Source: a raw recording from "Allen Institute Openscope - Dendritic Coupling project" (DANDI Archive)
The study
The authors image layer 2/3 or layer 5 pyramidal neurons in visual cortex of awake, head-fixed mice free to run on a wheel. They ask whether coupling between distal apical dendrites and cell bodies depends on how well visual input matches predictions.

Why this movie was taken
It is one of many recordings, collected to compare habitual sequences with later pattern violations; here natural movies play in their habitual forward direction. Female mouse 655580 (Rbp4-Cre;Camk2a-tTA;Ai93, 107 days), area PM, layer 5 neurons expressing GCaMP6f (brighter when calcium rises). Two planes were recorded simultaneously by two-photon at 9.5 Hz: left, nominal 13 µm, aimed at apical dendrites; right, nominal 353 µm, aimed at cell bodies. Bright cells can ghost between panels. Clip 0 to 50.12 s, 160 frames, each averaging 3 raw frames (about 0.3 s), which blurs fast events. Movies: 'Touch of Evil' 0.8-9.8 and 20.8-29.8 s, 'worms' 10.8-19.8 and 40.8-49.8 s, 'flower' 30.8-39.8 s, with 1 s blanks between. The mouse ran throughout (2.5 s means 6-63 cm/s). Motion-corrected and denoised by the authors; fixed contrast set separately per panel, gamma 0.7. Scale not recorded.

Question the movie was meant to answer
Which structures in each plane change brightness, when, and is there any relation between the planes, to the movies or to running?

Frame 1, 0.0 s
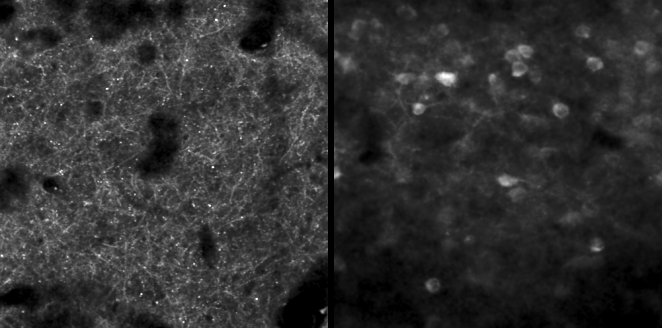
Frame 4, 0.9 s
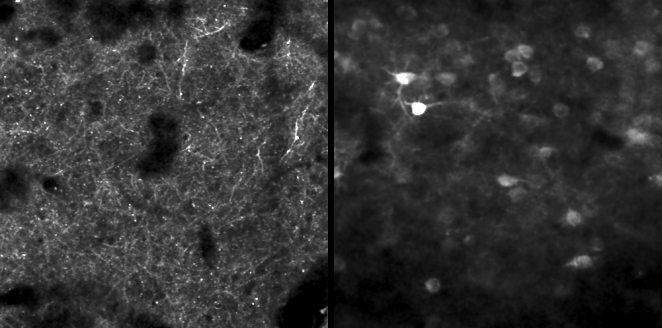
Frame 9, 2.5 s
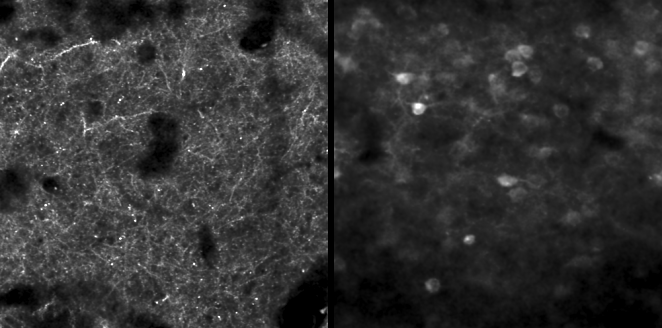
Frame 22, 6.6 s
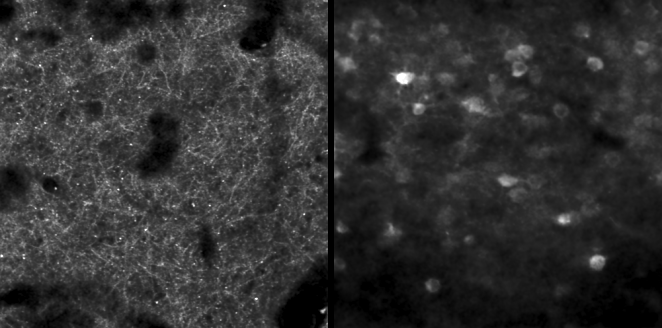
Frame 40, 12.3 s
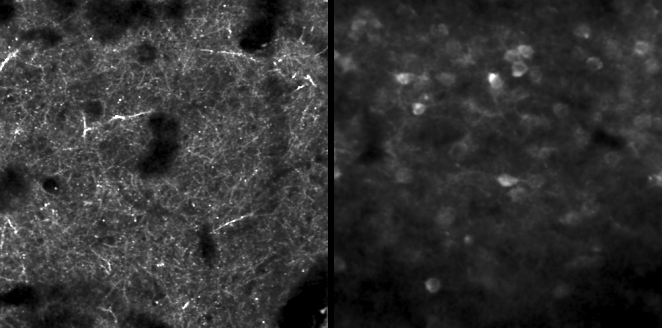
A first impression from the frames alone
One soma is active around the first three blanks, rising before film onset in two, then stops. Seen: this soma is bright and decaying in the blank at 0.0 s, rises from 10.4 s in the next blank (peak 11.3 s) and from 20.2 s in the third (intense by 20.5 s). It is dim at 29.9 and 31.2 s and at 40.0 s, so it drops out for the last two blanks. It also brightens weakly at 5.7 s and clearly at 25.5 s, and may be one of the cells peaking at 15.8 s, so an alternative is a slow rhythm of about 5 s that later stops. Inference: offset response, anticipation of the next film, or slow intrinsic or locomotion rhythm. The dropout precedes 'flower', the only film change breaking the alternation, but that link is a guess from one case.

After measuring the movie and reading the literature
Cell's flashes near film gaps: cause unresolved
A deep cortical neuron that seemed to be active around the gaps between films also fired just as strongly mid-film and fired again later, and its six visible events are too few to say whether it follows the films, the gaps or its own rhythm.

The test most needed came out negative: this cell's own events are not significantly locked to the blanks (p=0.10-0.15; 4 of 12 blanks over three sessions, p=0.12) nor to the film cycle (3 of 15 onset pairs, p=0.07; p=0.19 with interval shuffling). Its cause is open.

What is seen. One layer 5 soma is decaying at 0 s, rises at 10.4 and 19.9 s, just after a film ended, and does nothing in the blanks at 30 and 40 s: 2 of 4 fully seen blanks. The first reader's account needs two corrections. Events at 6.0, 15.8 and 25.8 s, in mid-film, are as strong and clearly belong to this cell. And it does not stop, since it fires again at 43.2 s. The first six peaks are 5.2 s apart with CV 0.12, unlikely for random events (P about 0.002) but picked from 89 ROIs. The same soma, re-found in two further sessions, shows neither pattern.

What the field does. With the target and duplicate ROIs removed, 22 of 64 ROIs repeat a time within the film, against 9.5 expected. Three of ten film pairs repeat: 1-2, 2-3 and 3-5 (r=0.16-0.28, z 5-8); film 4 resembles none, and each pair leans on 4-6 ROIs. Similar excess appears in three of four other natural-film movies and not in the reversed-film one. The target's mid-film rises begin 4.6, 4.6 and 4.7 s into films 1-3 and it is silent in film 4, so sparse film-driven firing with failures is my leading guess, at about 45%. Spontaneous or briefly rhythmic firing (33%) and an offset response (12%) remain. Anticipation cannot be separated from offset with fixed 1 s blanks.

What speaks against the film reading. Seven of ten film pairs do not repeat. The two same-label pairs here fail (z=1.0 and 0.8), while the repeating pairs have different labels. Either responses are shared across films or the captioned order is wrong; the stimulus table would decide and was not available.

Averaging three frames limits timing to 0.3 s and cannot make 10 s repeats, but 50 s is about 1.3% of the recording, enough for a chance run to look like a pattern that stops. Speed was similar in films 3 and 4, known only in 2.5 s bins.

Nearest known work is PMC8397750, sparse film-timed episodes with unstable gain in V1; nothing new beyond it is established. No paper on this dandiset was found.

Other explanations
Irregular or weakly rhythmic spontaneous firing, near 5 s for a while (about 33%). For: six quasi-regular events, P about 0.002 uncorrected; interval shuffling does not reject it. Against: with 89 ROIs such a run is less surprising; not seen in the other two sessions.
Offset response to the blank (about 12%). For: rises follow offset by about 0-0.6 s at two film ends; offset transients are known in related data. Against: absent in 2 of 4 blanks; mid-film events as large; p=0.12 over 12 blanks; in 15984826 near-blank rises start at 9.1 and 29.6 s, at or before film end.
Anticipation of the next film (about 3%): fixed 1 s blanks cannot separate it from offset; same evidence against.
Locomotion (about 5%): r=-0.15 with interpolated speed; speed in silent film 4 (40-57 cm/s) overlaps active film 3 (43-48). Only 2.5 s bins, so fast changes untested.
Artefact (about 2%): no relevant saturation or whole-field change; adjacent cells behave independently. Averaging three raw frames blurs onsets to 0.3 s but cannot create events or 10 s repeats. Motion correction and denoising act on the raw data beforehand and were not inspected. The 480 raw frames are about 1.3% of 37455, so the excerpt itself could make a chance run look like a pattern that starts and stops.

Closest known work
Nearest: PMC8397750 (opened, passages): V1 L2/3 cells show sparse episodes fixed in time within a repeated Touch of Evil clip, with unstable gain. Same: brief episodes at a film time that sometimes fail. Differs: V1 L2/3, 30 s clip, weeks. Left as new: nothing established; only another area and layer.
PMC8397766 (opened, passages): film responses in V1 drift across sessions. Differs: trial averages, V1.
PMC10192216 (opened, passages): population transients at stimulus onset and offset in the same L5 line. Differs: Gabors and visual flow, population mean.
PMC10781645 (opened, passages): periodic sequences in entorhinal cortex of wheel-running mice in darkness, tens of seconds to minutes; visual cortex recorded for comparison. Differs: period and area.
PMC13496207 (abstract opening only): intrinsic timing rather than prediction in ramping visual and parietal activity. Not opened.
PMC10619982 (abstract opening only): movie-fields in visual and hippocampal neurons. Not opened.

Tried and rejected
Blank locking by event shuffling, one and three sessions: not significant. Target film locking: p=0.07; interval shuffle p=0.19. Speed: r=-0.15. The same pattern of the target in two other sessions: not found. A circular-shift z for film similarity gave large z at r near 0 because its null was too narrow; replaced by cell permutation. A check still counted correlated ROIs and overstated weaker pairs; duplicate removal left 3 of 10 and removed the weak 1-3, 1-5 and 2-5 resemblances. Left-panel repeat at zero lag holds for films 2-3 (0.12) and 3-5 (0.09) but not 1-2 (0.00). The phase-match method detects repeats in four movies and none in reversed-film 15984874. Relabelling films by neural similarity: suggestive, carried by few cells.

